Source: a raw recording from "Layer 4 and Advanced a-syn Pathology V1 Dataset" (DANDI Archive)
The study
Alpha-synuclein preformed fibrils, which seed Lewy-like aggregates, were injected into mouse primary visual cortex (V1), and neuronal calcium was imaged there in vivo months later. The files do not say whether this mouse got fibrils or was a control.

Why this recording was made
It is one of many, collected to follow activity at an advanced stage. A live Thy1-jRGECO1a mouse was imaged by two-photon 12 months after injection, in a run labelled DG (read as drifting gratings; stimulus times not stored). jRGECO1a, a red calcium indicator in excitatory neurons, brightens when they fire; it does not label aggregates. Left: fluorescence, fixed contrast. Right: same field, dF/F above each pixel's 30th percentile in this clip, 0% (black) to +59% (white); fine speckle is noise, embossed edges are tissue motion. The clip is 150 frames, 0 to 59.6 s, from raw frames 60-659 of 1500 (10 per s), 4 averaged per frame, so brief events are blurred. Frames were rigidly aligned (up to 8 px) and smoothed; bleaching is uncorrected. Scale not recorded; the picture may be rotated or mirrored.
Question for this movie: does fluorescence change during the run, and if so where, when and in what pattern?

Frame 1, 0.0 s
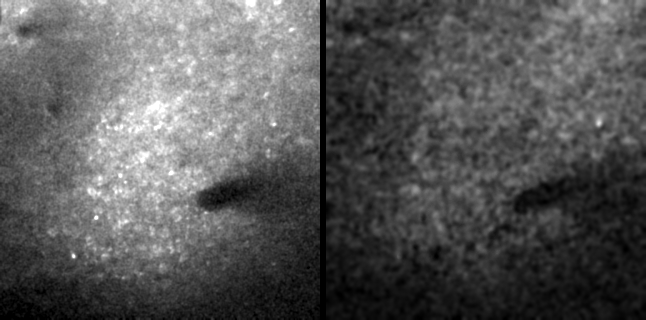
The tissue is the primary visual cortex of a live mouse, where jRGECO1a in excitatory neurons reports calcium that enters through voltage-gated channels when they spike, and through synaptic receptors and channels in their dendrites. The resting signal comes from a dense felt of fine puncta and diffuse glow, probably dendrites, axons and boutons packed as neuropil, with few clearly outlined cell bodies. Blood vessels carry no indicator and absorb light, which likely explains the dark elongated gap and the shadow beside it. Drifting gratings normally drive orientation-tuned subsets of V1 neurons, so the run can test whether activity is sparse, shared or suppressed. Alpha-synuclein aggregates could disturb synapses and excitability, but they are unlabelled and this mouse's treatment is unknown.

At the start, the neuropil sits moderately above its own low baseline across much of the upper and central field, while the vessel and dim margins stay near zero. That breadth fits shared, low-level population activity, but indicator not yet bleached or a small focal shift could also give it. One punctum stands out strongly; it coincides with a bright resting structure and has a dark flank, so slight tissue movement is as plausible as a calcium rise in a single process. No cell body is clearly firing.

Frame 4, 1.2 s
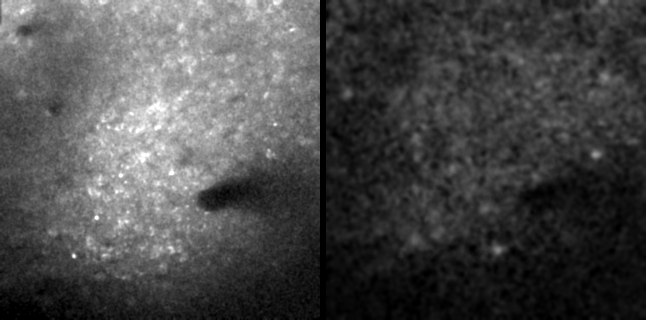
The shared neuropil signal sinks within about a second, and a few separate structures come up as it does. The fall spans the whole upper and central field and is largely smooth, from about 14% to 9% above baseline between 0.0 and 1.2 s, as expected if a burst of population activity just before the clip were winding down. In Thy1-jRGECO1a mice the indicator's half-decay is only about 110 to 180 ms (PMC6181368), so even allowing for frame averaging this slower fall probably follows declining activity rather than the sensor. It looks too fast for bleaching alone, and fine puncta keep their contrast, so a large depth shift is unlikely.

Against this fading background, one compact spot beside the vessel shadow and another at the lower neuropil edge emerge by 0.4 s, strengthen by 0.8 s and persist at 1.2 s. They could be small groups of processes or individual neurons in a calcium transient, or structures moving into focus. The earlier bright punctum fades and loses its dark flank, favouring movement over firing.

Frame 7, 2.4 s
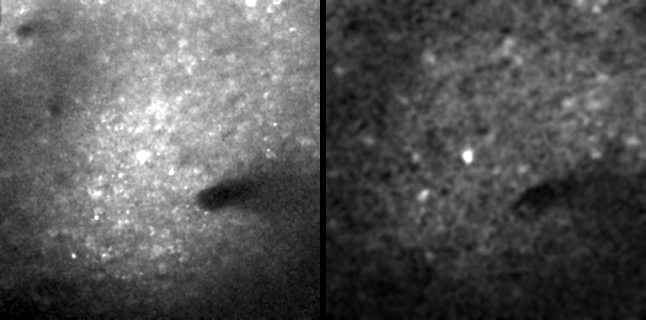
A compact structure in the central neuropil fires strongly, probably one small cell body or a thick dendrite cut across, while the surrounding network becomes active again. At 1.6 s the whole field is near its low point and this site is barely above it. By 2.0 s it is clearly up, and by 2.4 s it reaches the top of the scale. It also brightens in raw fluorescence in place, with no dark flank, which favours calcium entry during a burst of spikes over sideways movement. A second, weaker spot nearby rises with it.

The neuropil rises with them, most on the side above the vessel shadow, suggesting shared synaptic input or local spiking; in other mouse V1 work such neuropil modulations are highly coherent across the cortical surface (PMC5519560). This recovery argues against bleaching as the cause of the earlier fall. Fine puncta keep their contrast as the diffuse signal grows around them, which argues against more than a slight depth shift. Of the two earlier spots, the one at the lower edge has faded and the one beside the vessel shadow is weaker, so those rises were brief.

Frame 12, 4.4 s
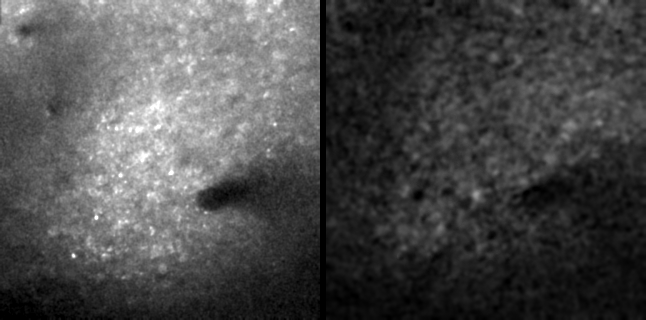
The compact central structure stops firing and its calcium clears, ending a transient of roughly two seconds. It is off the top of the scale from 2.4 to 3.2 s, so the shape of its peak is hidden; it is still near 50% at 3.6 s, falls to about 28% at 4.0 s and merges with the neuropil by 4.4 s, dimming in raw fluorescence too. In Thy1-jRGECO1a mice the indicator's half-decay is about 110 to 180 ms (PMC6181368), so staying high for over a second probably needed repeated spiking, with pumps and buffers removing calcium once it ended. A grating response is possible, but timing is unknown.

The neuropil peaks around 2.4 to 2.8 s and is already sinking while this structure stays bright, so local firing outlasted the shared signal. Fine puncta keep their contrast as it sinks, which gives no sign of a depth shift. The second spot is brief: it weakens at 2.8 s, is gone by 3.2 s, and its site is slightly dimmer than its surroundings by 4.4 s, so either a short burst or a small local shift could explain it. A faint new spot near the vessel tip remains uncertain.

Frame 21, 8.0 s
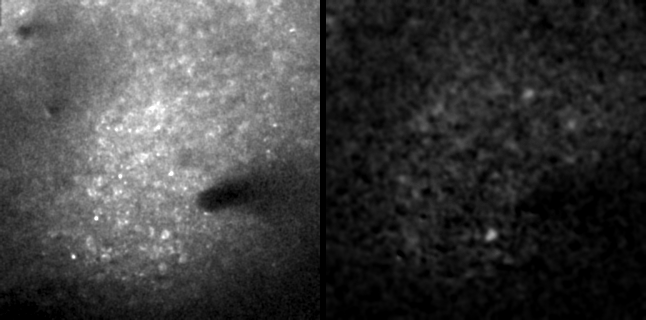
A scattered group of neurons fires in a brief, loosely coordinated episode and then falls quiet. The network is near its low point at 5.6 s, with only a few weak spots. At 6.4 s the neuropil rises broadly, probably from shared synaptic input or local spiking, as a cell at the lower edge fires strongly. By 6.8 s about ten compact structures are active, including one far above the vessel and a pair beside its shadow; one of that pair is triangular in raw fluorescence, suggesting a pyramidal cell body.

The lower-edge cell is already fading at 6.8 s while others hold through 7.2 s. These staggered time courses, with fine puncta staying in place, favour spiking over a focus shift. By 8.0 s the neuropil and nearly all these cells have returned toward baseline, but a different cell in the lower neuropil is now active. This resembles a sparse ensemble responding to a grating, but spontaneous or arousal-linked activity is equally possible without stimulus times.

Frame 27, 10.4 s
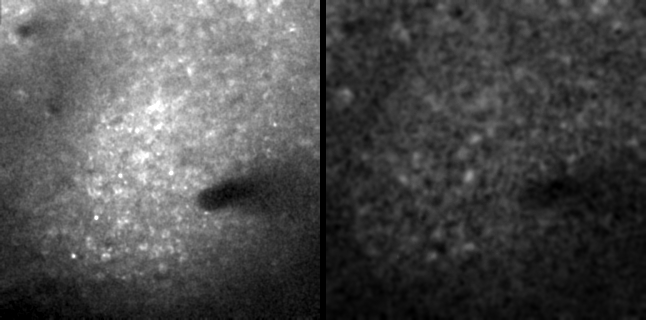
Individual neurons take turns firing while the network stays quiet, and shared activity returns only at the end. The lower-neuropil cell holds its calcium through 8.4 s and clears by 8.8 s. Two widely separated cells then rise, one in the dim upper margin and one at the lower edge; both peak at 9.2 to 9.6 s and decline by 10.0 s. The upper one also appears as a round body in raw fluorescence, favouring a firing soma over noise. Their near-matching time courses suggest common input, though one coincidence could be chance. A third cell, beyond the vessel shadow, is active around 9.6 to 10.0 s.

At 10.4 s the neuropil rises broadly, with a few weak new spots in its centre. Bright fixed puncta in the lower field keep their contrast within a few percent while the diffuse signal grows, so the rise is more likely shared activity than a change of plane. Arousal or locomotion could drive it, but behaviour was not supplied; the single-cell transients remain the firmer evidence of spiking.

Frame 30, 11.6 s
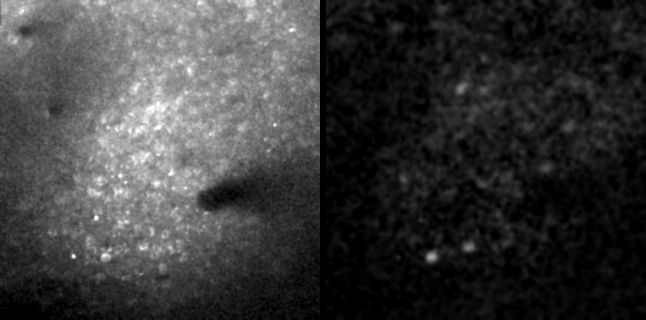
A second ensemble episode unfolds here: scattered neurons fire as the shared signal peaks and fades, and two lower-edge cells outlast the rest. At 10.8 s the neuropil is at its highest, and about ten compact structures rise within it, including an elongated one in the upper-central field with weaker neighbours and another at the neuropil's flank. By 11.2 s most hold or strengthen while the neuropil sinks, whereas the central spot of 10.4 s is already fading. That turnover in place favours spiking by different cells over one common focus shift.

By 11.6 s the neuropil is near baseline and the elongated structure is fading. Of the lower-edge pair, faint at 10.4 s, one is at its brightest, also in raw fluorescence, while the other has begun to decline. Shared input probably recruited the group, with these two spiking longer. Fixed puncta change contrast by only a few percent as the neuropil falls, so the fall is mainly fading shared activity, and a grating response cannot be separated from spontaneous activity.

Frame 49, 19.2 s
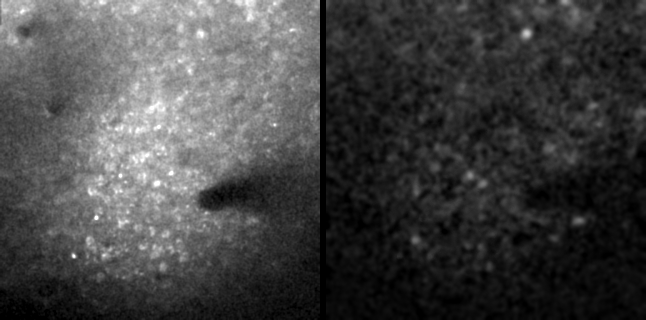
The network gives one more broad rise, then keeps a weak, shifting background while some of the same neurons fire again. The lower-edge pair clears by 12.8 s, with the neuropil lowest at 12.4 s. Neuropil then climbs to about 8% above baseline at 13.6 s, strongest above the vessel shadow, where a pair of sites lights up. From 14.8 to 15.6 s the brighter of the lower-edge pair and the elongated upper-central structure, both active at 11.6 s, are up again in place, and both fade by 16.8 s, when sites above the shadow are up once more. Recurrence in place, with fine puncta keeping their contrast, favours stable groups with shared input over repeated focus shifts.

A round body in the upper field fires two bursts, peaking at 14.4 s and 19.2 s and quiet at 16.8 s, also in raw fluorescence; this fits a soma. The lower-neuropil cell seen at 8.0 s fires again at 17.2 to 18.0 s, and a central pair rises at 18.4 s and is weakening by 19.2 s, as neuropil climbs slightly. No recurrence fixes a grating response without stimulus times.

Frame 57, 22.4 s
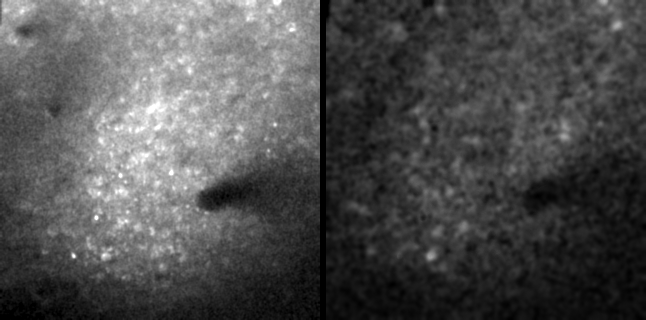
The previous episode ends, the network falls quiet, and a different set of neurons leads into a new shared rise. The round upper cell is fading at 19.6 s and at background by 20.4 s, while a lower cell, at the lower-edge site that fired at 9.6 s, peaks at 19.6 s, after the central pair has cleared. During the lull, a small cluster at the top margin comes up at 20.4 to 21.2 s and fades. A cell above the vessel shadow, only a trace at 20.8 s, is clearly active at 21.2 s and strong at 22.0 s, before the neuropil's broad rise at 22.4 s, so its spiking is not simply the shared signal. A lower-edge cell joins at 22.4 s.

Bright fixed puncta keep their contrast through that rise, so the diffuse signal probably grows from shared activity rather than from a change of plane. These very bright puncta barely change throughout. They may be lysosomal indicator deposits: in other work jRGECO1a puncta colocalise with the lysosome marker LAMP-1 (PMC4846379), and accumulation also occurs in Thy1 lines (PMC6181368).

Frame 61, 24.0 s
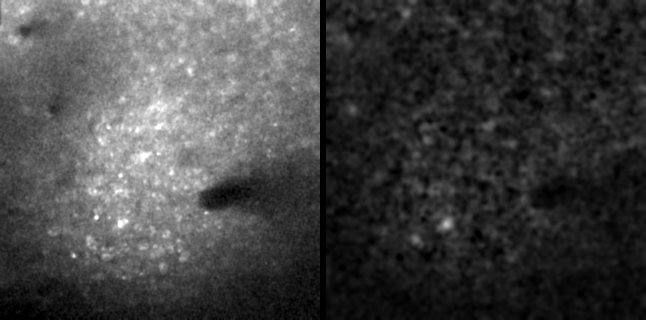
The episode that began near 22.4 s recruits more neurons, then ends in staggered order. The cell above the vessel shadow, an early leader, is already weakening at 22.8 s and near background by 23.2 s. The lower-edge cell peaks at 22.8 s, also in raw fluorescence, and is lost by 23.6 s. Several compact sites in the upper-central field, with others along the neuropil's flank and centre, rise at 22.8 s and stand out at 23.2 s while the neuropil sinks. Most fade by 24.0 s. This handover favours spiking by different cells, probably under shared input, with calcium cleared as each stops.

At 24.0 s the network is still sinking, about 7% above baseline, yet a lower-neuropil cell, faint at 23.6 s, is strongly up beside a weaker neighbour. Fixed puncta in the lower field are no sharper than they were during the shared rise, so firing explains this better than refocusing. A central structure sharpens in raw fluorescence without a clear dF/F rise at 24.0 s, so a small local change of position remains possible there.

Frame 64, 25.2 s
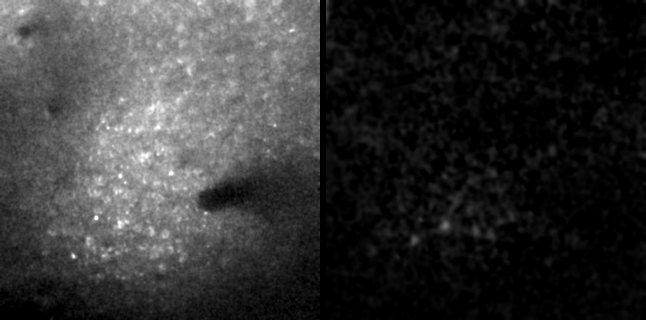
The lower-neuropil cell outlasts the episode and then winds down as the network around it goes quiet. Its calcium peaks at 24.4 s, stays high at 24.8 s and has mostly cleared by 25.2 s, with matching dimming in raw fluorescence. Nearby puncta and rings keep their places and definition, so a burst of spikes followed by calcium removal explains this better than refocusing. Its weaker neighbour changes little and is still slightly up at 25.2 s, so the two do not share one time course.

The neuropil keeps sinking, from about 7% above baseline at 24.0 s to under 2% by 25.2 s. A weak pair of sites in the upper field, clearest at 24.4 s, also fades. A faint line runs from the active cell toward the vessel tip at 24.8 and 25.2 s; it could be calcium in that cell's dendrite, but it is barely above noise. Firing is now very sparse, probably because shared drive has lapsed.

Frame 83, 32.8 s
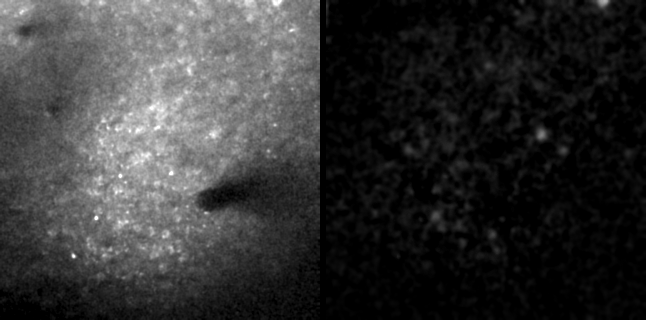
Shared activity rises twice with a collapse in between, while single neurons follow their own schedules. At 26.4 s the neuropil rises broadly, reaching the margins, as a compact central cell fires strongly, also in raw fluorescence; the round upper cell follows at 26.8 to 27.2 s. By 28.0 s dF/F is near zero everywhere, consistent with spiking stopping and calcium being cleared, though a slow decline in resting signal lowers this floor.

At 28.8 s a lower-neuropil neuron below the vessel tip is up with only a weak local rise around it. It peaks at 29.2 to 29.6 s, when the neuropil rises broadly again, so its onset leads the shared signal but its peak coincides with it. Its clear raw-fluorescence ring fits a soma whose nucleus excludes the indicator, and it sits where a cell fired at 8.0 and 17.6 s. It is weaker at 30.4 s, when a top-margin cell joins, and both are lost in the lull at 31.6 s.

The ring cell fires again at 32.0 to 32.4 s with a cell above the vessel shadow, and both are weakening by 32.8 s. A top-edge structure appears then and could have shifted into view.

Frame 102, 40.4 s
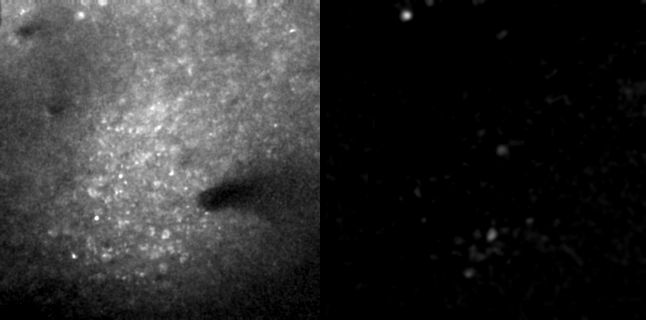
After a lull at 34.0 s, the network gives two broad rises and one more ensemble episode, then falls almost silent again. The neuropil peaks near 34.8 s as a ring-like cell on its flank and a lower-edge cell become active. By 36.8 s the flank cell is up again after a brief dip, while a top-margin cell and one far beyond the vessel shadow join, both visible as raw-fluorescence bodies. The second rise peaks near 37.6 s and is still broad at 38.0 s, with few distinct cells. Lower-field puncta are slightly softer from 35.6 to 38.0 s, in the quiet stretch as much as in the rise, so a slight focus change does not account for the rise.

At 38.8 to 39.2 s about ten structures are up, with the flank and lower-edge cells stronger again; this recurrence favours repeated bursts under shared input.

By 40.4 s most have cleared. The top-margin cell is strong again and the ring cell seen at 28.8 s is active again, so both still fire without shared drive. Neuropil is at or below baseline almost everywhere, much as at 28.0 s, probably from low activity on a slowly declining resting signal.

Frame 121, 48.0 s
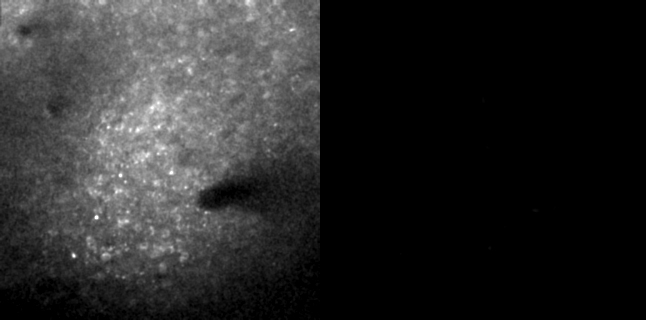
Neurons keep firing in turn with only weak shared drive. The top-margin cell is still strongly up at 41.6 s as a round upper-field cell joins it, both visible as bright raw-fluorescence bodies, with a weaker cell farther toward the flank and a slight neuropil rise. All three are near background at 42.8 s, probably as spiking stops and calcium is cleared. A central structure, roughly triangular in raw fluorescence, is up from 43.6 to 45.6 s at the site that fired at 2.0 to 3.6 s, so it is probably the same neuron. At 46.4 to 47.2 s the lower-edge pair, the elongated upper-central structure and the round upper body of 14.4 s rise together. Members of this set also fired together near 11 and 15 s, which suggests a recurring group.

By 48.0 s dF/F vanishes almost everywhere, even the usual speckle. Black here means below each site's 30th percentile, and the resting signal has been drifting down by about a third of a percent per second, probably through bleaching, so a quiet moment this late can fall below it. Puncta and dark gaps look as they did a second earlier, so a depth shift is not supported.

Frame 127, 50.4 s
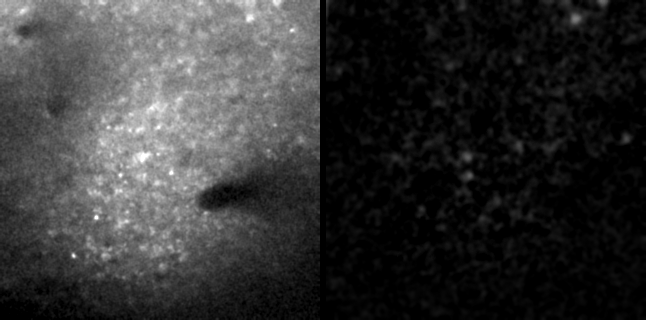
Neurons resume firing in sequence as the shared signal returns after the lull. A ring-like lower-neuropil cell leads: its calcium is rising at 48.4 s while almost everything else is still dark, is strong at 48.8 to 49.2 s, has mostly cleared by 49.6 s and is lost by 50.0 s. Its bright raw-fluorescence ring and the dark surroundings make this strong evidence of one soma spiking; it sits at the site of the ring cell of 28.8 s.

As it clears, the central triangular body, at the site active at 44.0 s, rises from 49.2 s, peaks near 50.0 s and weakens by 50.4 s. A cell beyond the vessel shadow stays modestly up from 49.2 s, and a round cell near the top margin joins at 50.4 s.

Only weak neuropil signal returns in dF/F, but raw fluorescence climbs about 12% from 48.0 to 49.2 s, as much as in earlier broad rises, with puncta in place. Bleaching would not reverse and no movement shows, so the blackout was probably a lapse in shared activity on top of the slow decline.

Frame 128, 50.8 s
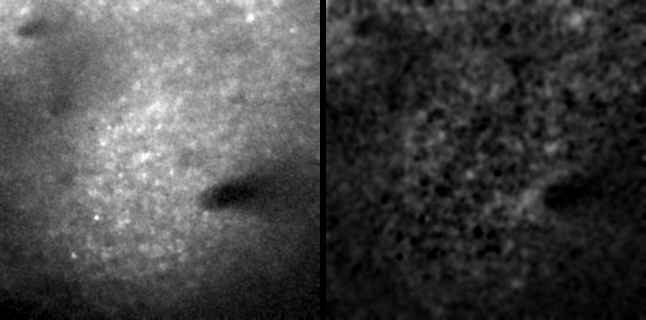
The tissue shifts abruptly, and the broad neuropil rise that comes with it is only partly interpretable as activity. Within 0.4 s the diffuse signal climbs across nearly the whole field. At the same time, many fixed bright puncta lose contrast in raw fluorescence and become dark holes in dF/F. Calcium entry would not dim these structures, so they have probably left focus or been smeared by motion. A bright patch beside the vessel tip, where the dark lumen now looks less distinct, fits displaced tissue too. Raw neuropil also brightens, so shared spiking or synaptic input may contribute, perhaps with arousal or locomotion driving both brain movement and activity, but a brighter plane could do the same.

Against this background, the round top-margin cell weakens and the central triangular body no longer stands out, consistent with their bursts ending. A spot above the vessel shadow is newly up, but refocusing could explain it.

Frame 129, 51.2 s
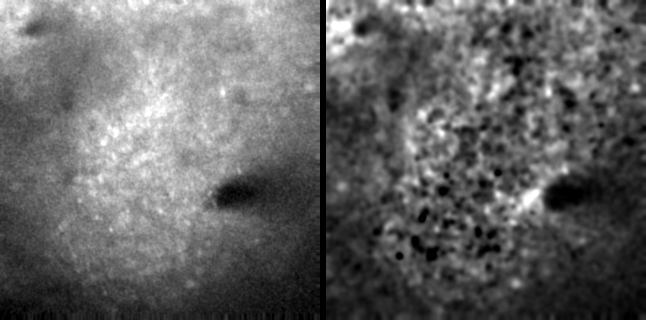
The brain moves further out of register here, so the tissue being sampled is now partly different, and this surge cannot be read as a population burst. The vessel lumen and the small dark gap in the upper margin are both displaced in the same direction, and the lumen's tip is cut shorter, with the vacated tissue beside it the brightest part of the dF/F map. The bright lower-field puncta that lost contrast at 50.8 s have largely disappeared, and their old sites are deeper dark holes. Loss without clear shifted copies, and a much larger displacement of the lumen than of the gap, suggest that movement in depth accompanies the sideways slip.

Raw neuropil is brighter as well, so real calcium entry may be hidden in this rise. Locomotion, grooming or arousal could move the brain and raise cortical activity together, but behaviour was not supplied. A compact structure well above the vessel shadow newly stands out, in raw fluorescence too; it may simply have entered the plane. The spot nearer the shadow stays up, now merged with the brighter surround, and the round top-margin cell is lost, through displacement as plausibly as silence.

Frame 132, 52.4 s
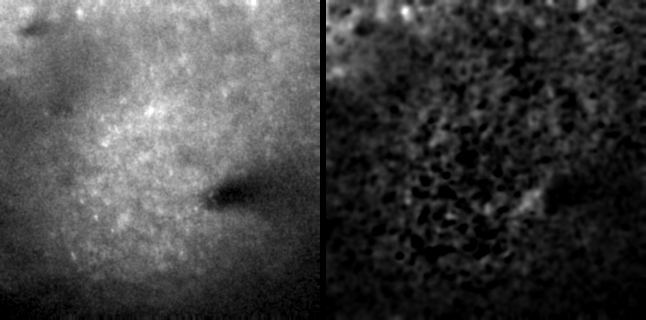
The displaced tissue stays out of place for about a second, then moves back, and the broad surge collapses with that move. From 51.2 to 51.6 s the vessel lumen and the dark holes nearly keep their places while neuropil brightens a little further, in raw fluorescence too. Blending of neighbouring frames would add such a late increment after a single sudden displacement, so it is not separate evidence of calcium entry; arousal- or locomotion-linked activity remains possible but unproven.

Neuropil eases at 52.0 s and by 52.4 s has lost about three-quarters of its surge, though it is still some 6% above baseline. At the same moment the lumen's tip extends back into the tissue it had vacated and the bright patch there shrinks. Calcium clearance may contribute, but so abrupt a fall with this shift probably reflects mostly a changed plane. The compact structure above the vessel shadow peaks at 51.6 s and is lost by 52.4 s, fitting a body that entered and left focus. Many holes persist, so registration has not fully recovered; a bright top-margin spot at 52.4 s, close to the top-margin cell of 40.8 s, therefore remains ambiguous.

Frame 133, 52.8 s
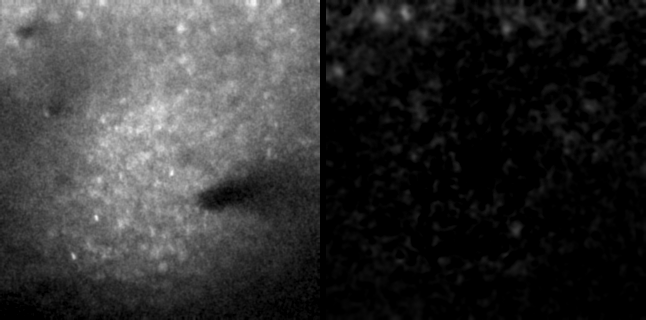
The brain slides back close to its usual position, and the surge ends with little calcium signal above baseline. The vessel lumen regains its earlier extent, the patch of tissue it had exposed loses its elevated dF/F, and bright puncta in the central and lower field reappear as their dark holes vanish. Their contrast is still only about 60% of its usual level, so the plane is not fully restored. Such recovery of fixed structures confirms that those holes came from displacement, not from a loss of calcium.

Neuropil falls to about 1% above baseline on average, with faint speckle remaining, close to its weak level just before the shift. This is less dark than at 48.0 s, and a return to the earlier quiet state explains it without further silencing.

A few sites stay weakly up: two near the top margin, one at the far flank and a small one below the vessel tip, which is not at the earlier ring cell. The top-margin spot from 52.4 s survives realignment at the site of the cell active at 40.8 s, which makes real activity there more plausible, though it is weaker now.

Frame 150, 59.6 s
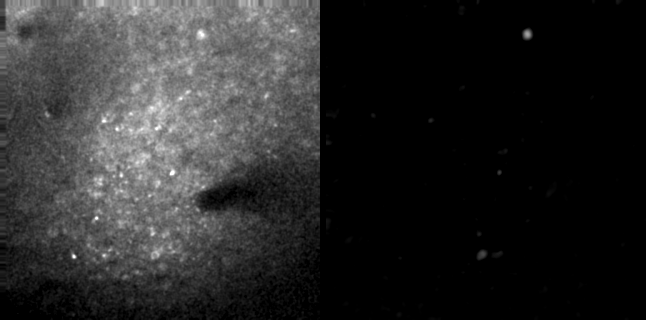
Only a few neurons rise above a field whose resting signal has declined, so the near-black end should not be read as network silence. Weak scattered signals persist at 54.0 s, and from 54.8 to 55.6 s the elongated upper-central structure is strongly up, also in raw fluorescence, with the round upper cell more modestly active. By 56.0 s it is only a trace and even the baseline speckle is gone. Raw fluorescence is lowest at 56.4 s and recovers by about 11% at 58.0 s, when faint speckle returns; a reversible swing of this size fits lapsed and returning shared drive on a slowly bleaching baseline.

The brain still rests slightly to one side and fine puncta match their former pattern less well than before the shift, so the plane is not quite the same. Tiny dF/F spots on these puncta fit refocusing better than spiking.

A ring-like lower-neuropil cell, not the one of 28.8 s, is weakly up at 57.2 to 58.4 s and again at 59.6 s. The round upper cell, active from 58.4 s, peaks at 59.2 s and stays strong at 59.6 s. Overall, sparse neurons fire in turn or in loose ensembles amid repeated shared rises, but a link to gratings or synuclein pathology cannot be tested here.

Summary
In this mouse visual cortex, excitatory neurons carry jRGECO1a, which brightens as calcium enters during spiking and dims as calcium is cleared. Neuropil, probably packed dendrites and axons, gives the shared signal, and compact spots or rings mark probable single neurons. Neuropil starts elevated, sinks by 1.2 s, and rises again repeatedly, peaking near 2.4, 6.8, 10.8, 13.6, 22.8, 26.4, 29.6, 34.8 and 37.6 s. Loose ensembles of about ten structures appear near 6.8, 10.8 and 39.2 s, with another group at 22.8 to 23.2 s. Individual neurons fire repeatedly: a ring-like cell near 8.0, 17.6, 29.6, 32.4, 40.8 and 48.8 s, a round upper cell near 7.2, 14.4, 19.2, 26.8, 47.2 and 59.2 s, and a central structure at 2.0 to 3.6, 43.6 to 45.6 and 50.0 s. The brain shifts at 50.8 s and is mostly back by 52.8 s, though not to quite the same plane, so that surge is mostly uninterpretable. The resting signal declines slowly throughout, which darkens the late dF/F.

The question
Partly answered. Fluorescence clearly changes, in two patterns. Sparse, compact sites across the upper, central and lower field brighten for about one to two seconds, singly or in staggered groups; the central structure at 2.4 s, the ring cell at 28.8 to 29.6 and 48.8 s and the round upper cell at 59.2 s are the firmest, with matching raw brightening. Broad neuropil rises recur irregularly, often three to four seconds apart, and collapse to near nothing, as at 28.0 s. Before 50.8 s fixed puncta keep their contrast within several percent and do not soften consistently with these rises, so the rises are probably mainly shared activity. The 50.8 to 52.4 s surge is mostly displaced tissue, and the dark end reflects lulls on a falling baseline. Grating responses, and any effect of synuclein, cannot be tested without stimulus times, treatment and controls.

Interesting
First, some cells start firing while neuropil is quiet (28.8, 48.8 s) and one central transient stays high for over a second; its peak is hidden by the display ceiling. This could mean sustained bursts with little shared drive, or unusually slow calcium clearance. I am fairly sure of the firing and unsure of the cause. Full-rate traces with neuropil subtraction, stimulus times and targeted recording would test it.

Second, some separated neurons recur together: the round upper cell and the elongated upper-central structure rise together near 6.8, 15, 27, 47 and 55 s, often with a lower-edge cell. This could be a stable ensemble under shared input, or similar tuning to a repeated grating. Confidence in the co-activity is moderate, low on the cause. A longer recording with stimulus times and tuning curves would separate these.

Third, very bright puncta persist through activity changes. In other work jRGECO1a puncta colocalise with the lysosome marker LAMP-1 (PMC4846379); this could be relevant where protein clearance is stressed, but this movie cannot link them to synuclein. Confidence is moderate that they are not active boutons, low on identity. Post-mortem staining for LAMP1 and phosphorylated synuclein, against control mice, would test this.

